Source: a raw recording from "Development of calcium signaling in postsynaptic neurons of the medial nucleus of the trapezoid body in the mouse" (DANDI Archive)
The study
The authors image calcium in MNTB neurons, auditory brainstem glycinergic cells each driven by a giant glutamatergic synapse (calyx of Held). Slices come from mice aged one day to three weeks, spanning hearing onset at about day 12; receptor agonists or trains of electrical stimuli are given.

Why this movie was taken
It is one of many recordings collected to compare calcium signalling across ages and stimuli, not picked for its content; it may be uneventful. Female mouse, postnatal day 21; electrical stimulation at 100 Hz, times not stored. Widefield GCaMP fluorescence, brighter as calcium rises. Left: fluorescence, fixed contrast, not corrected for bleaching. Right: dF/F against each pixel's running 40 s median after removing a linear trend, lightly smoothed; black -2.3%, dark grey no change, white +6.8%. Slow or sustained changes are therefore suppressed on the right. Paired light and dark edges there suggest tissue movement; horizontal bands or uniform shifts may be optical. No motion correction. 97 frames, about 2 s apart, 0 to 192.2 s of the clip (every second raw frame from 31 to 223 of 240, so brief events may be missed); pixels binned 4x4. Scale not recorded; view may be rotated or mirrored.

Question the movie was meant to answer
Does calcium in MNTB neurons at this age change with 100 Hz stimulation and, if so, in which cells, when and how?

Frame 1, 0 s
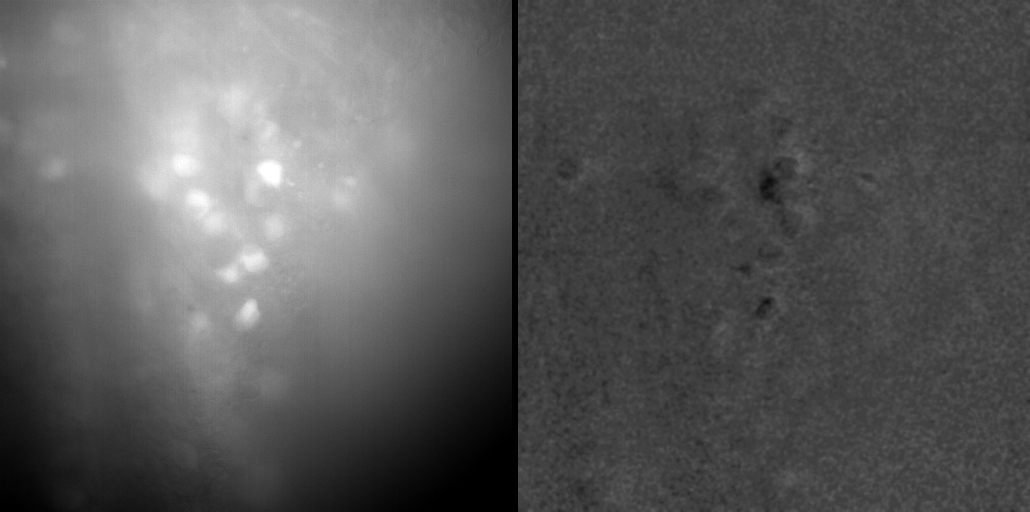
The MNTB principal neurons, glycinergic cells that turn excitation from the opposite ear into fast inhibition for sound-localization circuits, appear here as a loose cluster of about a dozen GCaMP-bright somata in a hazy glow from out-of-focus tissue. Each normally receives one calyx of Held, whose glutamate opens AMPA and NMDA receptors and drives a spike; other work describes calcium entering mainly through these receptors and secondarily through voltage-gated channels (PMC3289649), with possible contributions from stores. Pumps, exchangers and buffers clear it. By P21, past hearing onset, AMPA and NMDA currents are fast, although reports differ on how far NMDA currents shrink, and strong Kv3 and Kv1 conductances keep spikes brief. 100 Hz is therefore well within this synapse's range, and calcium entry per spike is probably small.

At this moment no soma shows a clear calcium rise, and the dF/F field is near baseline. A patch beside the brightest soma and a lower neuron sit below their running median, which could mean calcium is about to rise, but adjacent faint light edges make slight tissue movement a strong alternative. The brightest somata need not be active: indicator expression, focal depth or high resting calcium, including in damaged cells, could explain them. Whether stimulation has already begun is unknown.

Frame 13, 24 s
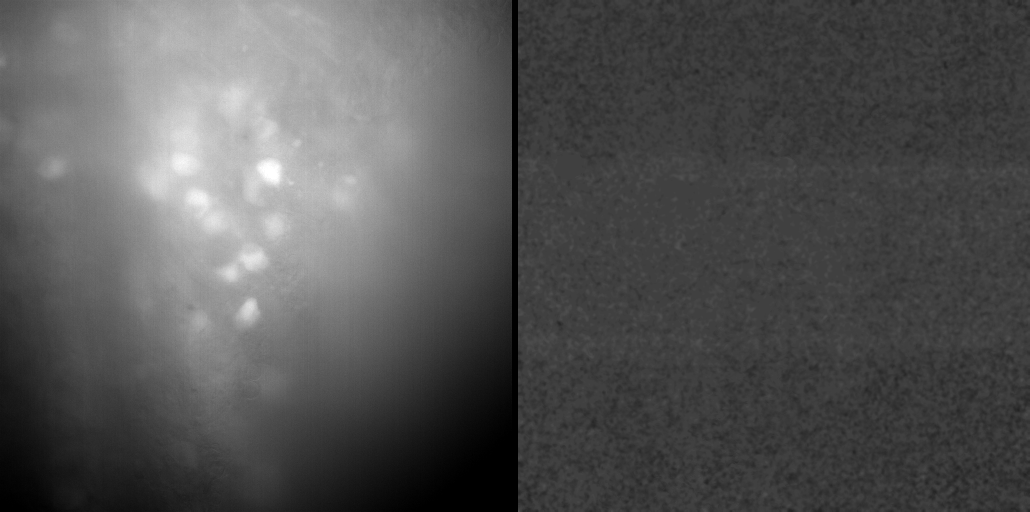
Three MNTB neurons begin to brighten slowly over these 24 s, probably because their resting calcium is creeping up, while most of the cluster holds level or fades slightly. The isolated soma, the round cell below the brightest soma and a blurred soma on the cluster's near flank each gain roughly 12 to 17% in brightness over their surroundings by 24 s. Each cell brightens across its disc without changing its outline, which a focus shift should not do. The change takes tens of seconds, far slower than calcium entry during a brief spike train, and the running baseline hides most of it; the isolated soma's faint lift at 20 s is the part that shows through.

The deficits beside the brightest soma and in the lower neuron weaken by about 8 s and are gone by 16 s. The somata drift together by less than a twentieth of a cell width, and paired edges fade in several cells at once, so those deficits reflect tissue settling. The field-wide bands are optical. No fast response marks a train.

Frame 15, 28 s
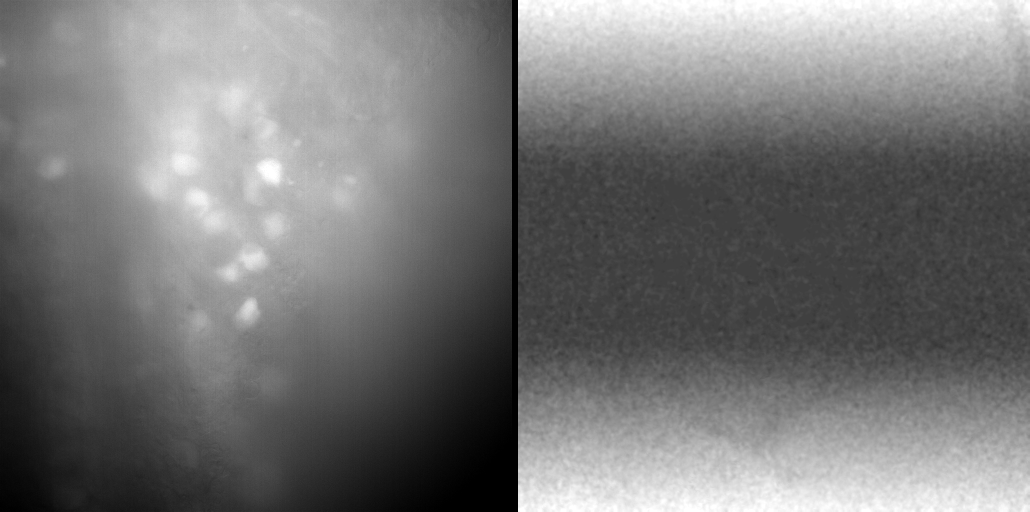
The slow brightening of individual MNTB neurons continues while no fast response appears. By 28 s the isolated soma stands about a fifth brighter over its surroundings than at the start, and the round cell about 15%, whereas their neighbours do not share the change; a slow calcium rise confined to those cells is the likeliest reading.

At 28 s, fluorescence jumps along two opposite margins of the field within one sampled interval, while the middle, which holds nearly all the bright somata, stays at baseline. The jump runs straight across cells, neuropil and dim tissue alike, with no soma outlined in it. Calcium entry driven by calyces should instead mark individual neurons, so this is almost certainly a change in illumination or exposure timing during camera readout. The uppermost soma and the faint cells toward the lower margin lie where it could mask a small rise.

The central somata show no abrupt step at 24, 26 or 28 s. The optical jump might coincide with equipment switching, but nothing here ties it to stimulus onset.

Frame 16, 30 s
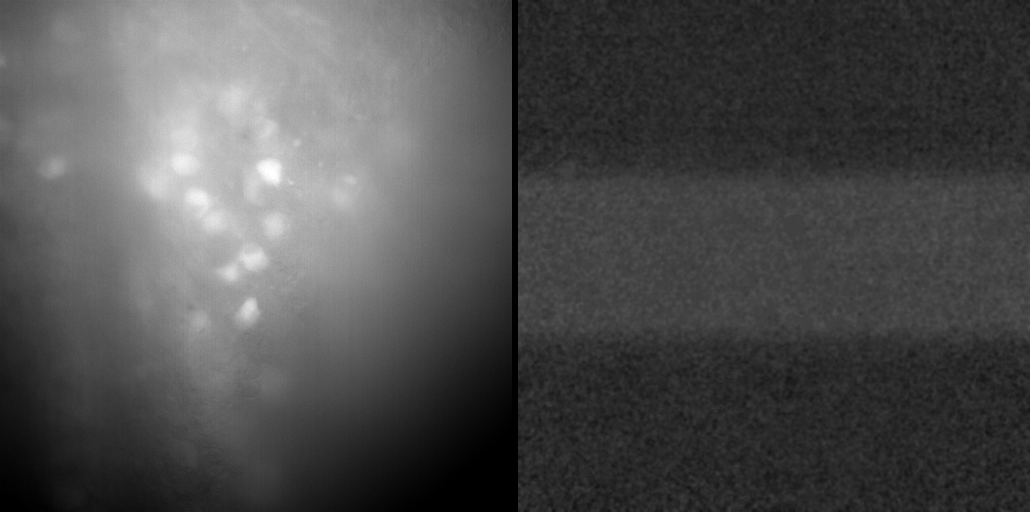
The slow calcium rises in the isolated soma and the round cell go on at 30 s, with both cells about 20 to 30% brighter over their surroundings than at the start, but no MNTB neuron responds abruptly. The rises are too gradual to stand out against a baseline that follows them.

The marginal brightening has vanished within one sampled interval and both margins now sit slightly below baseline. The middle, where most of the bright somata lie, looks faintly lifted by comparison but is within about 0.1% of baseline, and its straight borders cross cells and dim tissue alike, so this is not calcium entering the cluster. A reversal this fast strengthens the illumination or readout-timing explanation.

With the glare gone, the uppermost soma and the faint lower cells show no leftover rise. This argues against a lasting response hidden at 28 s, though a small transient that pumps and exchangers cleared within about 2 s could have been missed. Whether the train has begun remains unknown.

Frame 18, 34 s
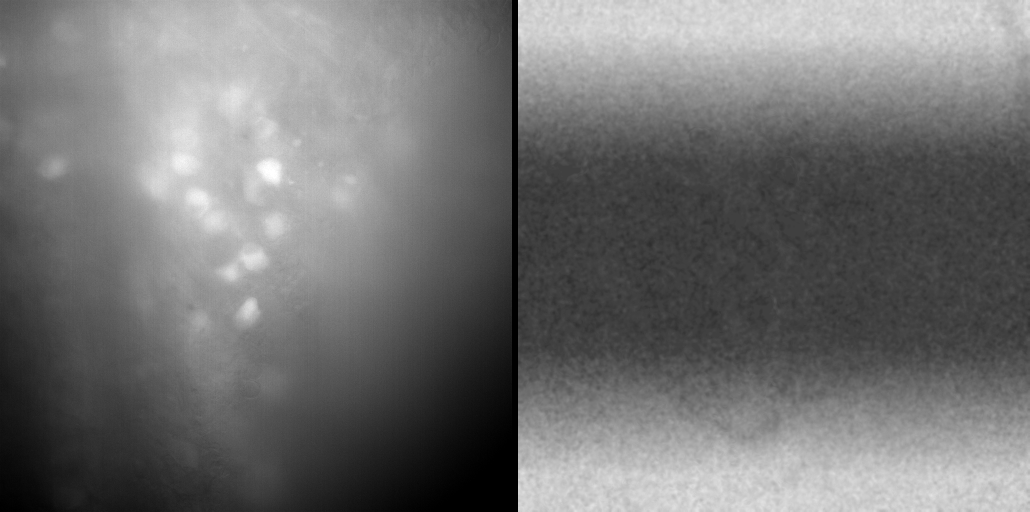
The isolated soma and the round cell keep brightening at 34 s, now about 40% and 25% above their starting brightness over surroundings, as expected if calcium is accumulating slowly in those neurons. No MNTB neuron shows a fast rise. At 32 s the whole field sits near baseline, including the uppermost soma and the faint cells toward the lower margin, so the sub-baseline margins at 30 s left no lasting change in any cell.

At 34 s both margins jump again, across cells and neuropil together. This second episode, about 6 s after the first, fits a recurring illumination or readout fault and weakens the idea of a single switching event at stimulus onset. Within the lower glare, a faint rounded contour in dim tissue below the main cluster brightens slightly less than its surroundings. It is not a calcium rise; slight movement or an out-of-focus structure seems likelier than a real fall in calcium.

The middle of the field escapes the fault, so its cells remain the more reliable witnesses, and none steps up as a train response should.

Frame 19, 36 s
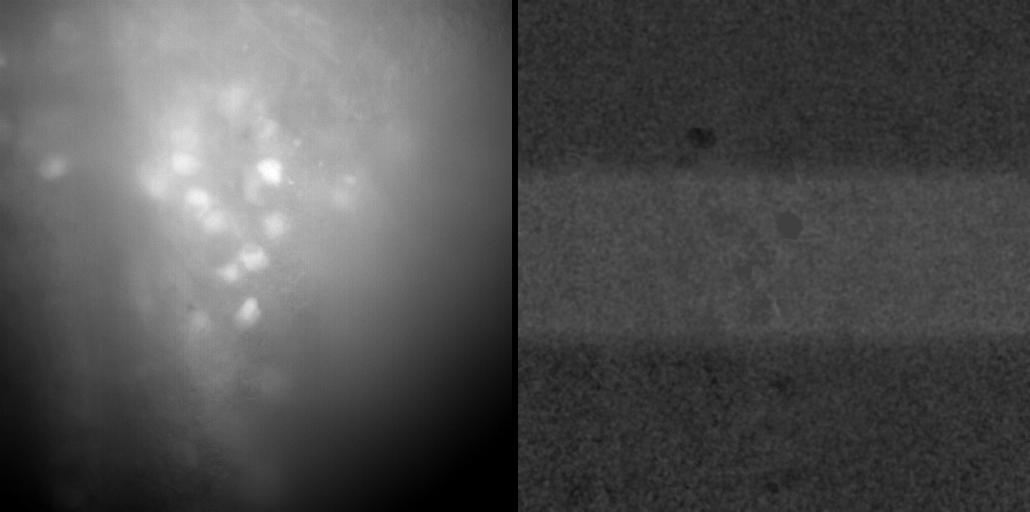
The round MNTB cell below the brightest soma is rising steadily at 36 s, although it looks unchanged: its disc stays exactly at baseline and free of grain. A cell that brightens monotonically is its own running median, so this disc marks a slow rise rather than steady calcium. The cell is about 30% brighter over its surroundings than at the start, and the isolated soma about 40%, with unchanged outlines, which favours calcium over focus.

Both margins have fallen slightly below baseline, and the middle is lifted by about 0.3% across cells and neuropil alike, the same optical reversal seen at 30 s.

One upper-left soma in the cluster looks darker than its neighbourhood, but its fluorescence is not falling; it has begun to brighten slowly and faintly, and it sits below a baseline that bends upward with it. A light sliver along the lowest bright soma fits slight movement. These gradual, separately timed rises do not mark a stimulus, and its onset remains undetermined.

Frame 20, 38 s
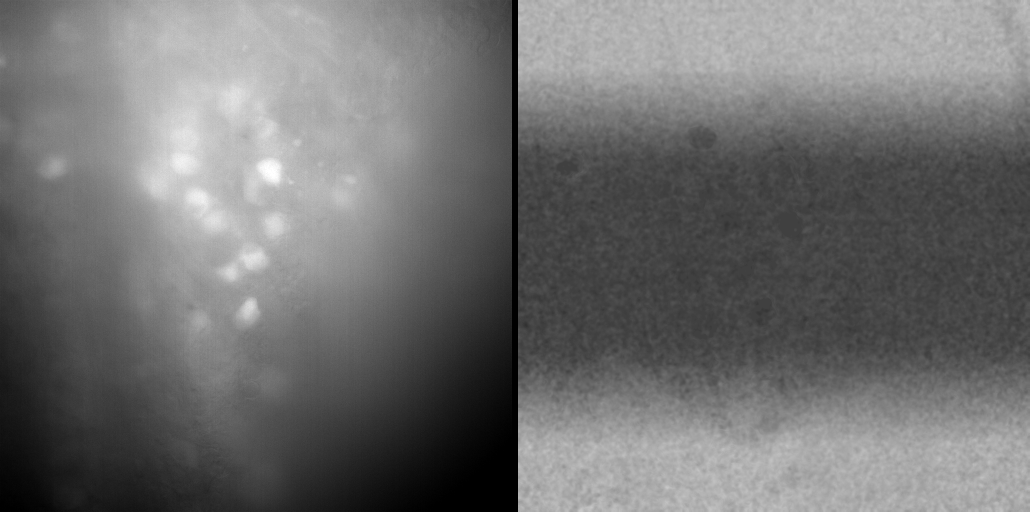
Slow calcium rises continue in several separate MNTB neurons at 38 s, without any fast response. The isolated soma, the round cell and, more faintly, the upper-left soma are all still brightening over their surroundings, while adjacent cells fade slightly.

The upper-left soma stays darker than its surroundings in dF/F for a second sample, and the isolated soma now shows a similar small deficit. Both are nevertheless gaining fluorescence, so the deficits come from a running baseline that handles slow rises poorly, not from calcium falling or focus slipping. The round cell's grain-free disc has the same origin.

Both margins brighten again across cells and neuropil together, a third episode after those at 28 and 34 s, so this remains an optical fault rather than a recruited population. The light sliver along the lowest bright soma has largely faded, which supports brief movement there. Nothing yet marks the train's onset.

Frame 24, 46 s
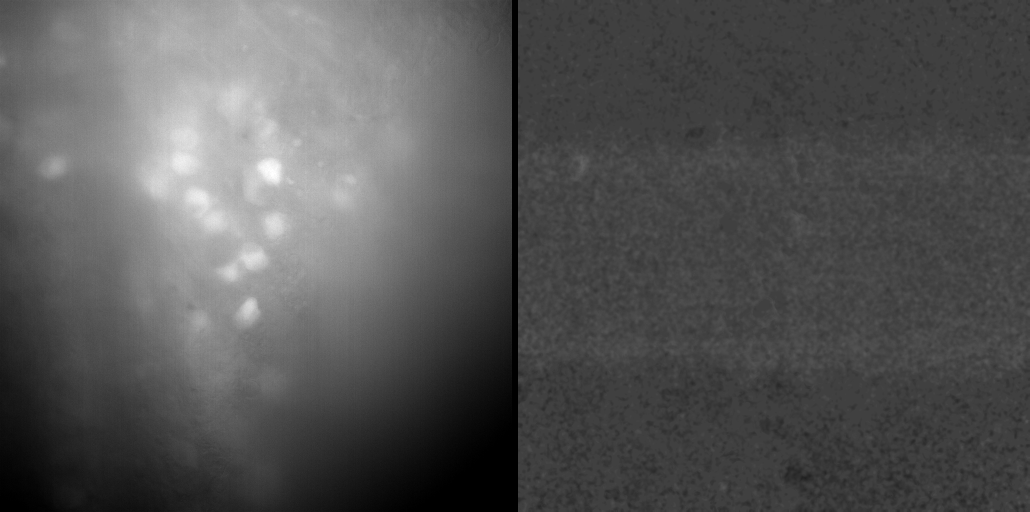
The round MNTB cell and the isolated soma reach about half again their starting brightness over surroundings by 46 s, and the isolated soma's rise is slowing. The upper-left soma, which started later, is now brightening fastest for its size. The rises are staggered by tens of seconds and skip adjacent cells, so each neuron seems to load calcium on its own schedule rather than under shared calyx drive. What drives them is not visible: slow depolarization, store release or damage-related calcium loading are all possible.

The upper-left soma's apparent dark disc lasts through 42 s and then disappears, as does the isolated soma's, because the baseline catches the rising cells rather than because calcium recovers. Light edges then appear on the same side of the isolated soma and the round cell, which may add a little shared displacement.

Both margins keep their glare through 40 s, return near baseline by 42 s, lift faintly at 44 s and fall back at 46 s, always across cells and neuropil together, so this remains optical. Nothing yet marks the train's onset.

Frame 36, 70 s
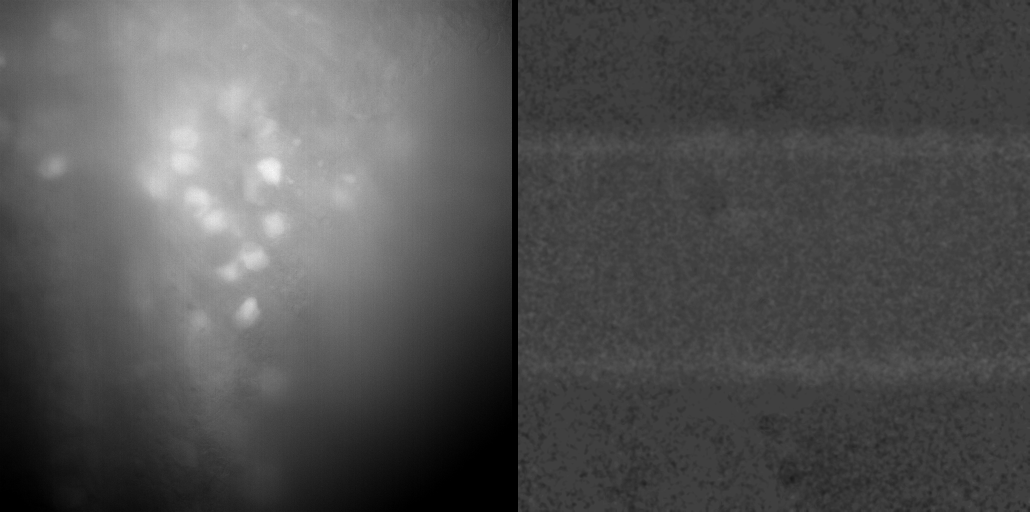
A further MNTB neuron, in the chain on the cluster's left, brightens slowly between about 46 and 68 s, gaining about a quarter in brightness over its surroundings before levelling off. It is the cell faintly lifted at 66 and 70 s, and the touching soma that sits below baseline has really dimmed a little. Opposite changes in two touching cells, with steady positions and outlines, fit separate calcium changes better than a focus or slice shift. The upper-left soma also finishes its rise in this interval, the round cell levels off, and the isolated soma peaks near 58 s and begins to decline. The sequence from cell to cell argues against one shared stimulus.

Faint light slivers at 58 s on the edges of several central somata are gone by 62 s. A small slice movement is likelier than brief firing in several cells.

The margins glare at 56, 62 to 64 and 68 s and fall near or below baseline between, across cells and neuropil alike, so this is the same optical fault. No fast response appears, and train onset is still unknown.

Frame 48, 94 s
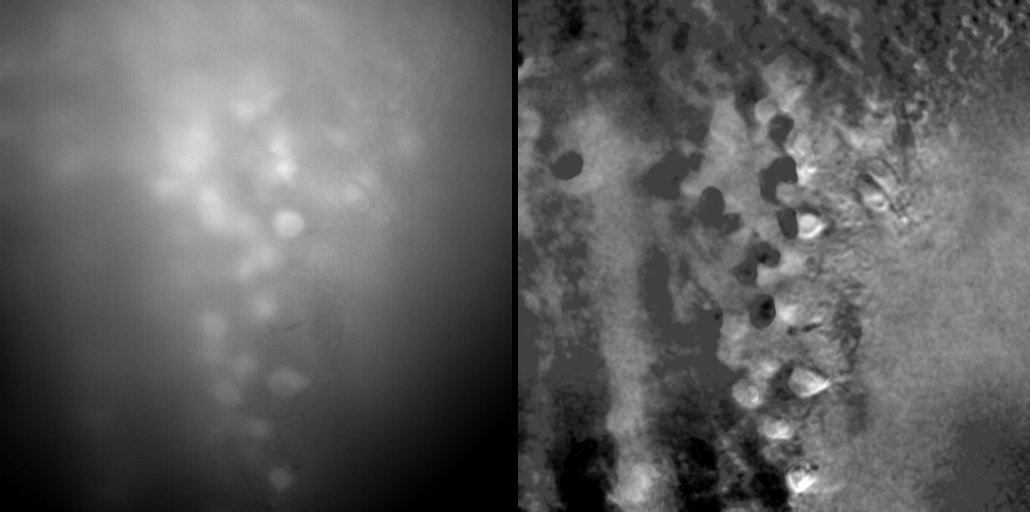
The slow calcium rises have levelled off in most affected MNTB neurons, with the isolated soma declining gently, when the slice jolts. The somata shift together by about a third of a cell width at 92 s and over half by 94 s, and another depth comes into focus: the isolated soma and upper-left cluster blur, while the round cell and faint lower neurons sharpen. Calcium entry alone cannot do this.

Two other 100 Hz recordings in this set, from different animals aged P7 and P21, also jump and brighten at 90 to 94 s of their clips; two more, one using 50 and 100 Hz, do not jump then. A shared protocol step, probably the train or its switching, is therefore a better explanation than chance slippage.

Fluorescence also rises by about 1 to 4% across cells and dim tissue by 94 s. Stimulus-driven calcium in afferents and out-of-focus neurons, activity-linked flavoprotein fluorescence, or tissue bulging could each cause this. No soma is a clear separate responder, but focus change could hide one. The soma-shaped lifts from 78 to 90 s are not activity: those cells stay flat or fade, and the baseline already includes frames after the jolt.

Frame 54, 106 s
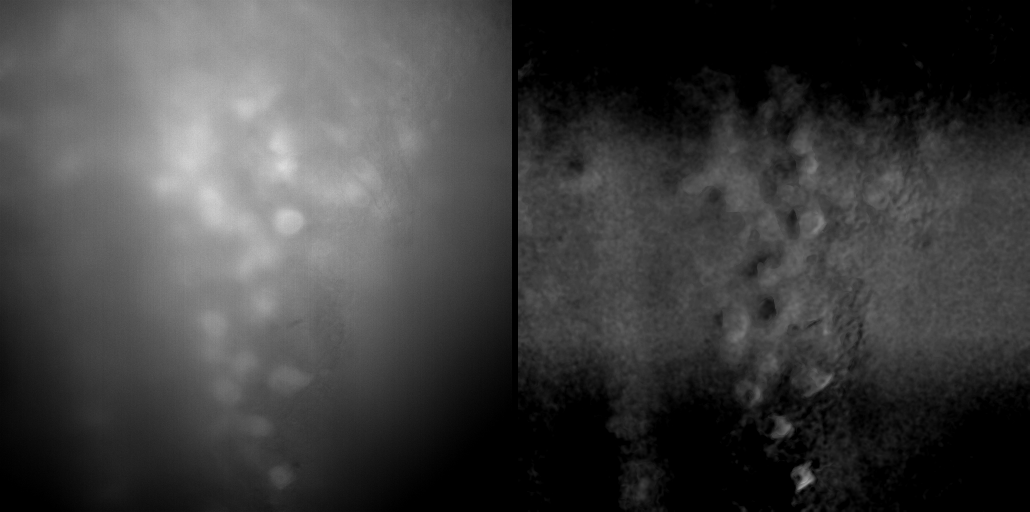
The tissue-wide brightening around the MNTB fades between 94 and about 102 s, nearly back to its earlier level on the cluster's left and only partly on the other side. The slice is about as displaced at 102 s as at 94 s, so sideways movement alone does not explain the decay. A diffuse stimulus-evoked signal clearing over several seconds is possible; settling focus is an equally good alternative. The somata give no clear answer: most central cells dim by about a fifth from 94 to 96 s as focus settles, while the lowest cells hold steady.

The slip peaks at 96 s, at roughly two thirds of a soma's width, and the slice then starts back while sliding sideways. The lifts over the lower neurons shrink toward rims and crescents while the dark patches where somata used to lie fade alongside them. Calcium clearance could not fill vacated positions, so this shared fading is the running median catching up. The lowest soma keeps a compact lift longest, without a transient.

The margins fall at 96 to 98 s, glare at 100 to 104 s and drop sharply at 106 s, across cells and neuropil alike, again the optical fault.

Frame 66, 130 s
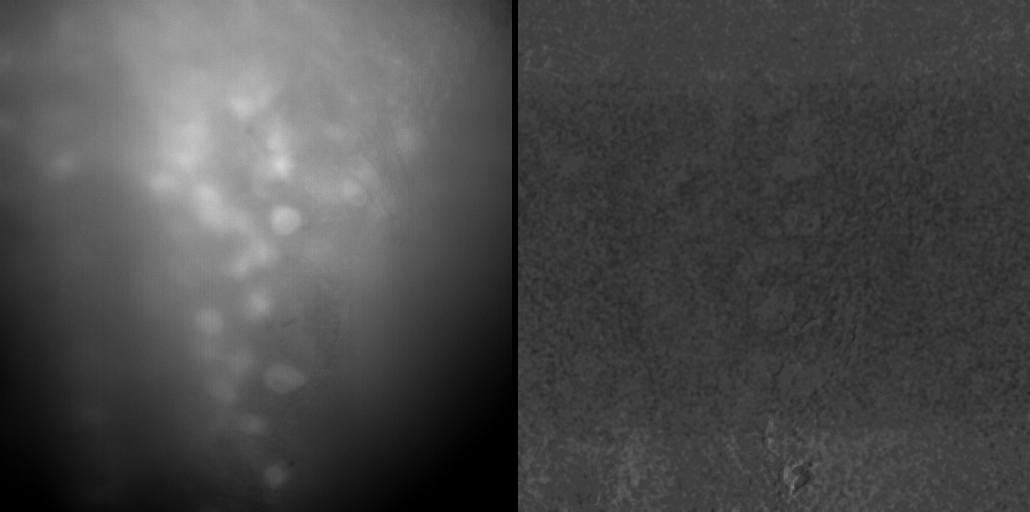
The MNTB neurons show no convincing calcium response through 130 s, while the slice relaxes partway back. The somata have recovered over a third of the slip by 130 s but keep sliding sideways, so they are not retracing their path exactly. The isolated soma sharpens again, so focal depth is probably recovering too; its clearer appearance need not mean calcium entry, and several central cells brighten together as focus returns.

The central cells' lifts and the vacated dark patches persist at 110 s but vanish together by 114 s, about 20 s after the slip. That is half the median window, as expected if the baseline switches to the new position. Calcium clearance would not erase both at once, so this strengthens the movement explanation.

The lowest soma and its neighbour keep weak lifts through 122 s, then shrink to edges and outlines by 130 s, favouring residual drift over a sustained response. Margin swings through 126 s still cross cells and neuropil alike. At 130 s the central cells show no abrupt change, though weak or slow calcium changes remain possible beneath the focus recovery.

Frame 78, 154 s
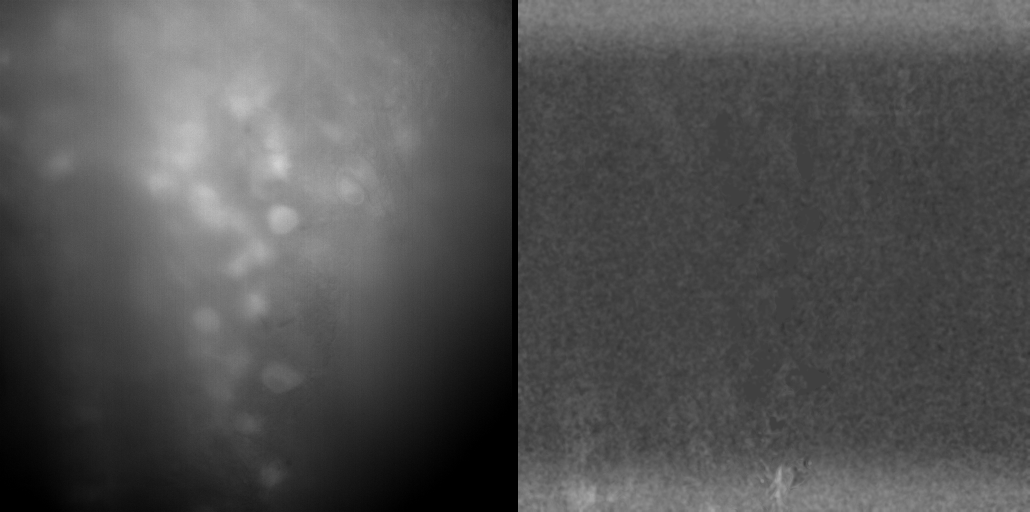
The MNTB neurons still show no convincing calcium response through 154 s, while the slice creeps on by about a tenth of a soma's width. All the somata shift the same way, and the isolated soma stays in focus, so this is probably slow mechanical relaxation after the slip. The central cells show no abrupt change throughout.

At 142 s the lowest soma and the small neuron above it look faintly lifted together, but neither holds a transient once its drift is allowed for: each stays within about 0.2% of the local tissue brightness of a smooth course. The lowest soma instead fades gradually relative to its surroundings, as focus change or bleaching could produce. By 154 s its lift is a sliver on the side toward which it is drifting, which favours displacement.

The margins swing between glare and deficit across cells and neuropil alike, so they mark neither excitation nor recovery. A response smaller or briefer than this sampling can catch remains possible.

